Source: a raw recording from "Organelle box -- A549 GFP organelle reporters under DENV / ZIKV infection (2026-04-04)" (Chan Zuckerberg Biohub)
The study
Live A549 human lung adenocarcinoma cells, each well carrying one GFP-tagged organelle marker, were imaged in 3D every 6 hours on a spinning-disk confocal, either uninfected or infected with Dengue or Zika virus. The collection allows organelles and cell shape to be compared between conditions over time.

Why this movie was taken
It is one field of the uninfected control (well B1; the other control well is B4), one of 18 control fields with this marker. Left panel: GFP-tagged GOLGA2, a Golgi apparatus marker, as a maximum projection that may not span the full cell depth, shown with gamma 0.7; the brightest parts can saturate. Right panel: label-free phase of the same field, one plane. 0.352 µm per pixel. Five frames, at 0, 6, 12, 18 and 24 h after the first; filming began a few hours after virus was added to the infected wells. No virus was added here, and no channel reports infection. Cells can move, divide or detach unseen between frames. Bleaching, drift and focus are uncorrected. The field was not chosen for what it shows and may be uneventful.

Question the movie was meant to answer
Without virus, what do the GOLGA2 signal and the cells in phase look like over 24 h, and does anything change?

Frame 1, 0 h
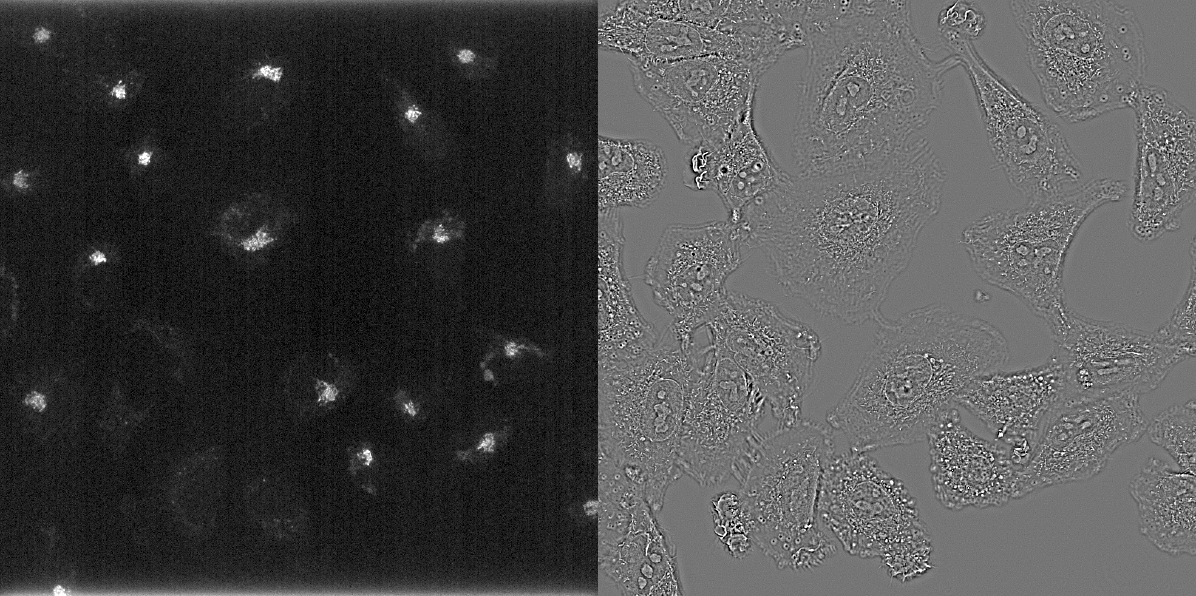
These A549 cells are interphase lung epithelial cells that keep their Golgi as a single hub beside the nucleus, where cargo arriving from the endoplasmic reticulum is modified and sorted. GOLGA2 (GM130) is a matrix protein on the cis face, the side that receives this cargo. Other work shows that it helps tether incoming vesicles and link stacks into a ribbon, while dynein carries Golgi membranes along microtubules toward the centrosome (PMC8834581). The ribbon normally disassembles at mitosis and re-forms in the daughters. Dengue and Zika use the secretory pathway to mature and leave the cell, so this uninfected well shows how much Golgi shape varies without virus.

At the start, most labelled cells hold GOLGA2 in one compact, granular cluster, consistent with an intact, centralised Golgi. In a few cells, weaker arms or scattered puncta curve partly around the nucleus, so the ribbon is looser even without infection. Some cells show only faint, dispersed puncta; they may express less tag, or have a Golgi that is spread out or outside the projected depth. In phase, the cells are mostly flat and well attached, with visible nucleoli, broad thin margins and open space, about a quarter of the field, to move into. At least two cells at the free edge of the group are already filled with coarse granules, probably vacuoles or lipid droplets; one of them still holds a compact Golgi, so the granules do not require a dispersed one. A few small, blebbed, refractile bodies are probably dying cells or their remains.

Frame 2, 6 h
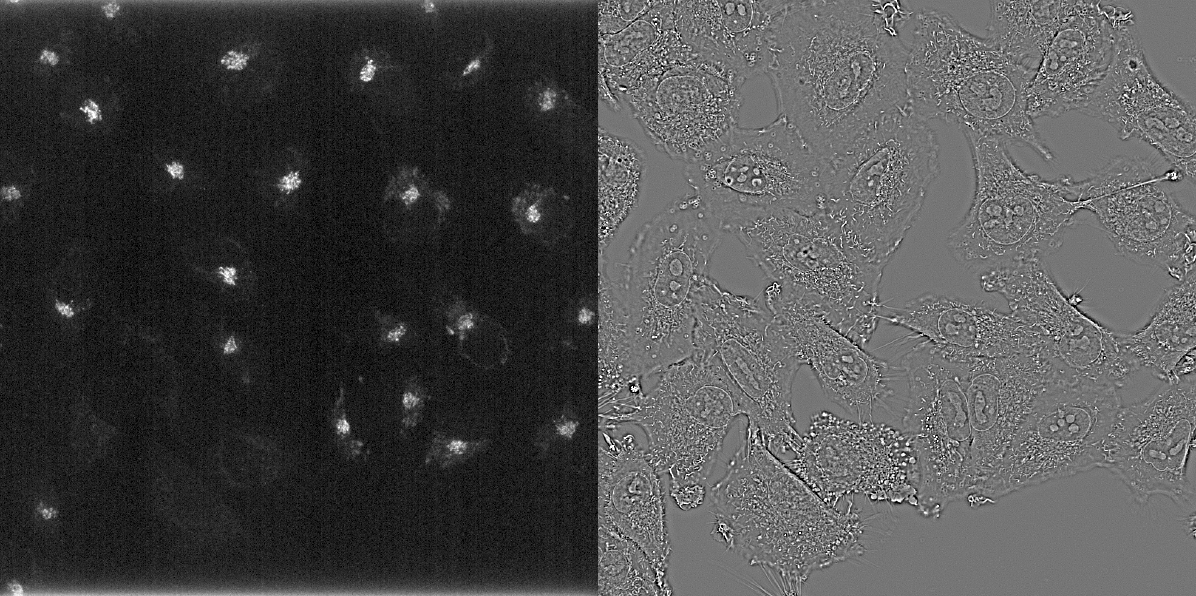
The cells have migrated and respread while keeping their Golgi centralised. Cell outlines and neighbours differ so much that few cells can be matched across the 6 h gap, yet nearly every well-labelled cell still holds GOLGA2 in one granular cluster. Dynein transport and ribbon linking probably keep regathering the stacks as the cells move.

About 25 clusters are now visible, up from about 19. Division may contribute, but no mitosis was caught, and migration or stage drift could also bring cells in. In phase, the cells remain mostly flat and nucleolated, and thin fibres trailing from some edges suggest recent retraction. One cell in the lower part of the group is contracted and coarsely granular, so it may be stressed.

A few cells surround the compact core with a weaker halo, and one shows a thin, nucleus-sized ring joined to its cluster. This is probably Golgi membrane draped around the nucleus, though tag on nearby membranes is possible. Such variation arises without virus.

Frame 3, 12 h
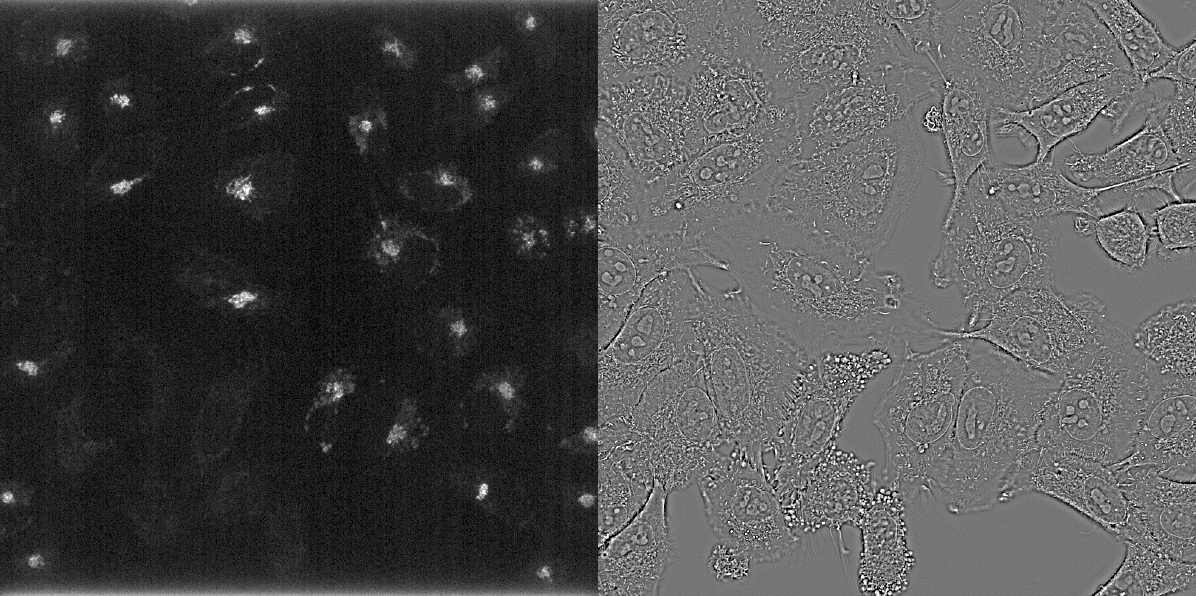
Cells are dividing in this interval, and two pairs of probable daughters appear to be at different stages of rebuilding the Golgi. Two small, thick-edged neighbours near the edge of the group are still joined by a narrow bridge and hold GOLGA2 as scattered puncta. This is best read as late cytokinesis, with mitotic Golgi fragments not yet gathered; similar bridged pairs with scattered puncta occur in other uninfected fields.

A second, flatter pair lies where one cell lay at 6 h. Each member has a main cluster on the side away from its partner and thin arcs on the near side of its nucleus, and a refractile spot between them is probably the midbody. Elsewhere, daughters form a larger Golgi ribbon by the centrosome and a smaller one near the midbody, on opposite sides of the nucleus, before the two fuse (PMC4679863). Chromosome separation itself was not caught.

In at least three other cells, GOLGA2 arcs follow the edge of a nucleus visible in phase, which strengthens the earlier reading of perinuclear membrane. Most remaining cells keep one central cluster; about 30 clusters are now visible, and division probably contributes to the rise.

About three adjoining cells are packed with refractile granules, more conspicuous than before. They may contain vacuoles or lipid droplets, and nearby blebbed debris suggests some death. Their GOLGA2 is too weak to show whether their Golgi is affected, and no virus was added here.

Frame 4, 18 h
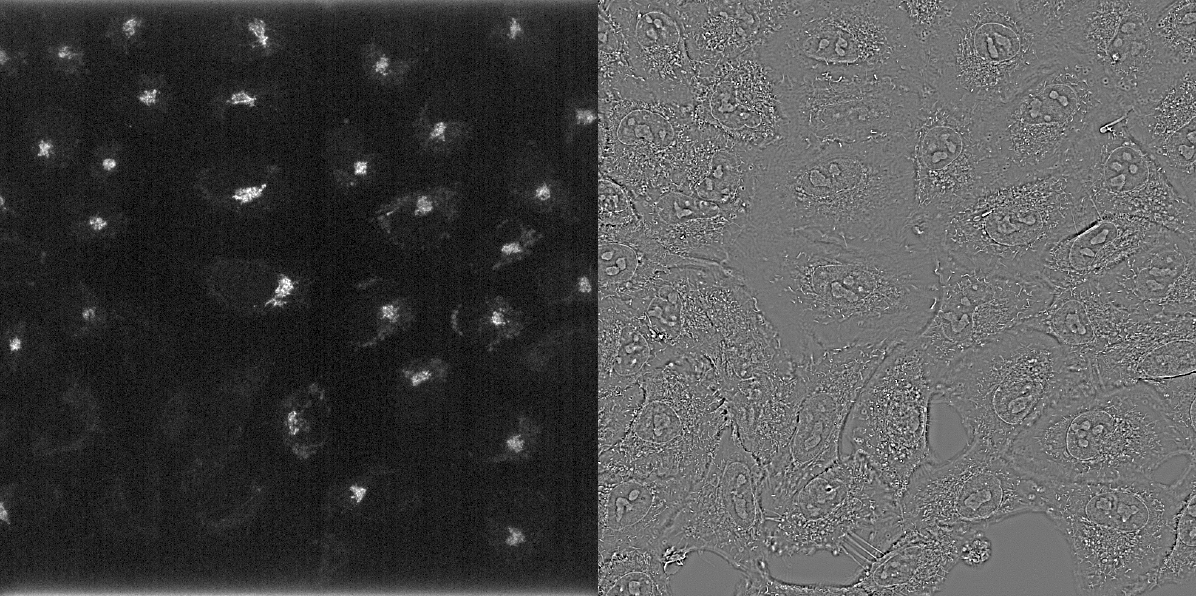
The probable daughters have gathered their Golgi into single clusters, while the cells spread into a nearly continuous sheet. The flat pair that held mirror-image arcs at 12 h is probably still in place, and each member now has one compact GOLGA2 cluster with no separate mass on the shared side. This fits the smaller, midbody-side Golgi joining the main one within 6 h, although the joining was not seen.

The bridged pair with scattered puncta is no longer recognisable, and the cells now in that area are flat with compact clusters. This also fits Golgi reassembly and respreading after division, but migration could have swapped the cells.

Bare space falls from about a tenth of the field to a few per cent with almost no change in the number of Golgi clusters, so spreading and migration probably did most of the closing in this interval. Perinuclear arms remain in a minority. One cell has arcs around its nucleus where two such cells lay at 12 h, but which of them it is cannot be settled, so persistence of the same arms is unproven. Another has an arc across the nucleus from its cluster, probably joined by membrane too faint or deep to see.

The most refractile, granule-packed cells are gone, with mostly flat, nucleolated cells in their place. They may have recovered, detached or moved away. One contracted, coarsely granular cell remains beside a gap, and its GOLGA2 forms a loose ring of clumps around a brighter patch, so its Golgi may be loosened by stress.

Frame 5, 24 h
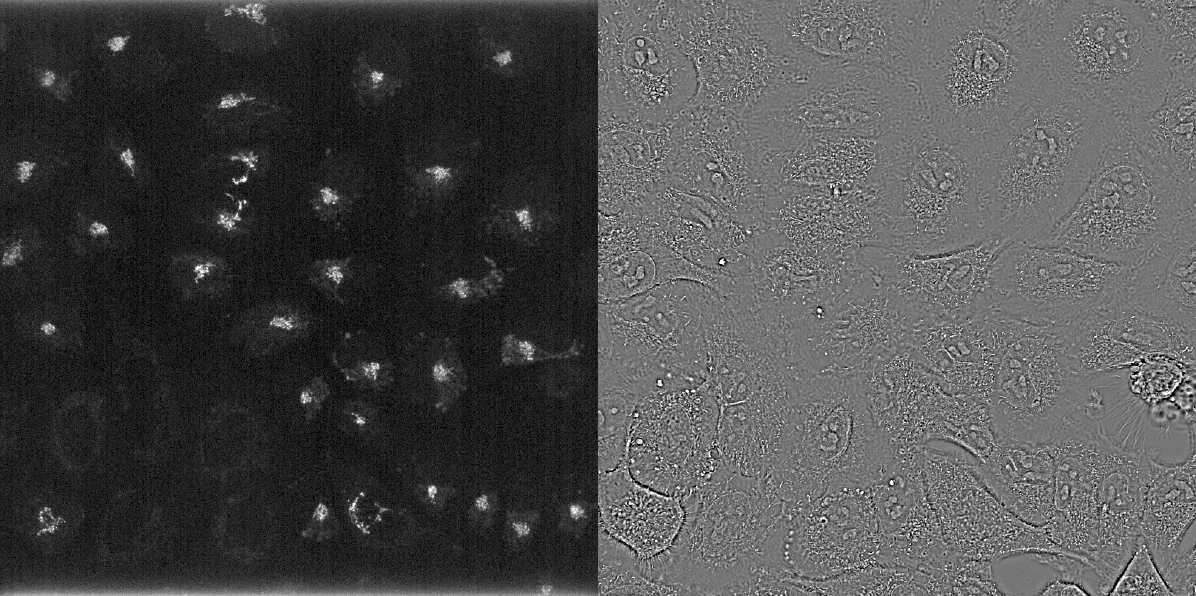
Another pair of cells looks freshly divided, and its daughters appear to be rebuilding their Golgi. Two granular neighbours hold near mirror-image GOLGA2: each has a main cluster away from the other, about 25 µm apart, and a broken arm curving toward their shared border, where a small refractile spot is probably the midbody. In other cells, daughters form a larger Golgi ribbon by the centrosome and a smaller one near the midbody, which then moves around the nucleus and joins the main one during cytokinesis (PMC4679863). A pair with the same layout and spot was present at 12 h, which makes chance pairing unlikely, though neither mitosis nor fusion was caught.

Two cells farther down hold GOLGA2 in open, fragmented loops. One is thick-edged, contracted and coarsely granular, so its Golgi may be loosened by stress or recent division.

Most other labelled cells still keep a compact Golgi, so this remains the uninfected norm through 24 h. About 33 clusters are now visible, against 19 at the start, as expected of a proliferating culture, although cells entering the field also count. At one side, a rounded cell with only faint, diffuse GOLGA2 trails retraction fibres across a local gap beside blebbed bodies. The blebs favour death over mitosis, and no virus was added. Elsewhere the sheet is almost closed.

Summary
A549 cells gather their Golgi beside the nucleus. In other work, dynein draws Golgi membranes toward the centrosome (PMC8834581) and GOLGA2 helps tether vesicles and link stacks, so cargo from the endoplasmic reticulum meets one sorting hub. At 0 h, most labelled cells hold GOLGA2 in one granular cluster, with open space between cells and a few coarsely granular cells at the free edge. By 6 h, they have migrated and respread without losing this arrangement. At 12 h, two pairs look recently divided: one is still bridged and holds scattered Golgi puncta, the other holds mirror-image clusters and arcs around a probable midbody. About three cells are then packed with refractile granules. By 18 h, the cells form a nearly continuous sheet, the mirror-image pair probably has one compact Golgi per cell, and the most granular cells are gone. At 24 h, another mirror-image pair appears, two other cells hold open, fragmented Golgi, and a rounded cell beside blebbed bodies suggests local death. Visible clusters rise from about 19 to 33 over the day through division, movement into view or both. The processes between frames were not seen.

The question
The movie answers this partly. Without virus, GOLGA2 stays mainly in one compact juxtanuclear cluster per well-labelled cell in all five frames, while phase shows mostly flat, nucleolated cells that move, divide and fill the gaps: bare space falls from about a quarter of the field to almost none. What changes is the minority: perinuclear arms are clearest at 12 and 18 h, and scattered or paired forms at 12 and 24 h are best explained by division. Three other uninfected fields, from both wells, also fill in, keep mainly compact Golgi and include rounded pairs, mitotic-looking cells or scattered puncta. Arms, fragments, granular cells and occasional death therefore cannot by themselves indicate infection. Six-hour gaps and uncertain cell matching cannot give rates or causes, or show whether the Golgi of a given cell changes systematically; following single cells with frequent imaging is needed.

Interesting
1. Mirror-image GOLGA2 pairs with a refractile spot between them appear at 12 and 24 h, and a bridged pair with scattered puncta at 12 h. They probably mark successive steps of Golgi rebuilding after mitosis: puncta, then a main mass and a midbody-side mass, then, as the first mirror-image pair suggests by 18 h, one cluster. I am fairly confident they are daughters and moderately confident of the order. Imaging every 5–10 minutes with DNA, centrosome and midbody markers would test this.

2. One group of neighbouring cells stays weakly labelled in every frame, with peak GOLGA2 signal mostly several times below that of surrounding cells, and some at 24 h show faint rings around the nucleus instead of a bright cluster. They may be a low-expressing clone, with the ring being tag on the nuclear envelope or endoplasmic reticulum, or background. The regional pattern is clear, its cause is not. Antibody staining for endogenous GOLGA2 and an endoplasmic reticulum marker, plus untagged cells, would separate these.

3. Coarsely granular cells are present from 0 h, become most refractile at 12 h and are mostly gone by 18 h, though single contracted granular cells remain at 18 and 24 h with loose or looped Golgi. This could mean reversible vacuole or lipid storage, stress, or detachment. At 0 h one granular cell keeps a compact Golgi, so the link to Golgi shape is weak, and confidence in the cause is low. Lipid, lysosome and death dyes with frequent imaging would distinguish these.

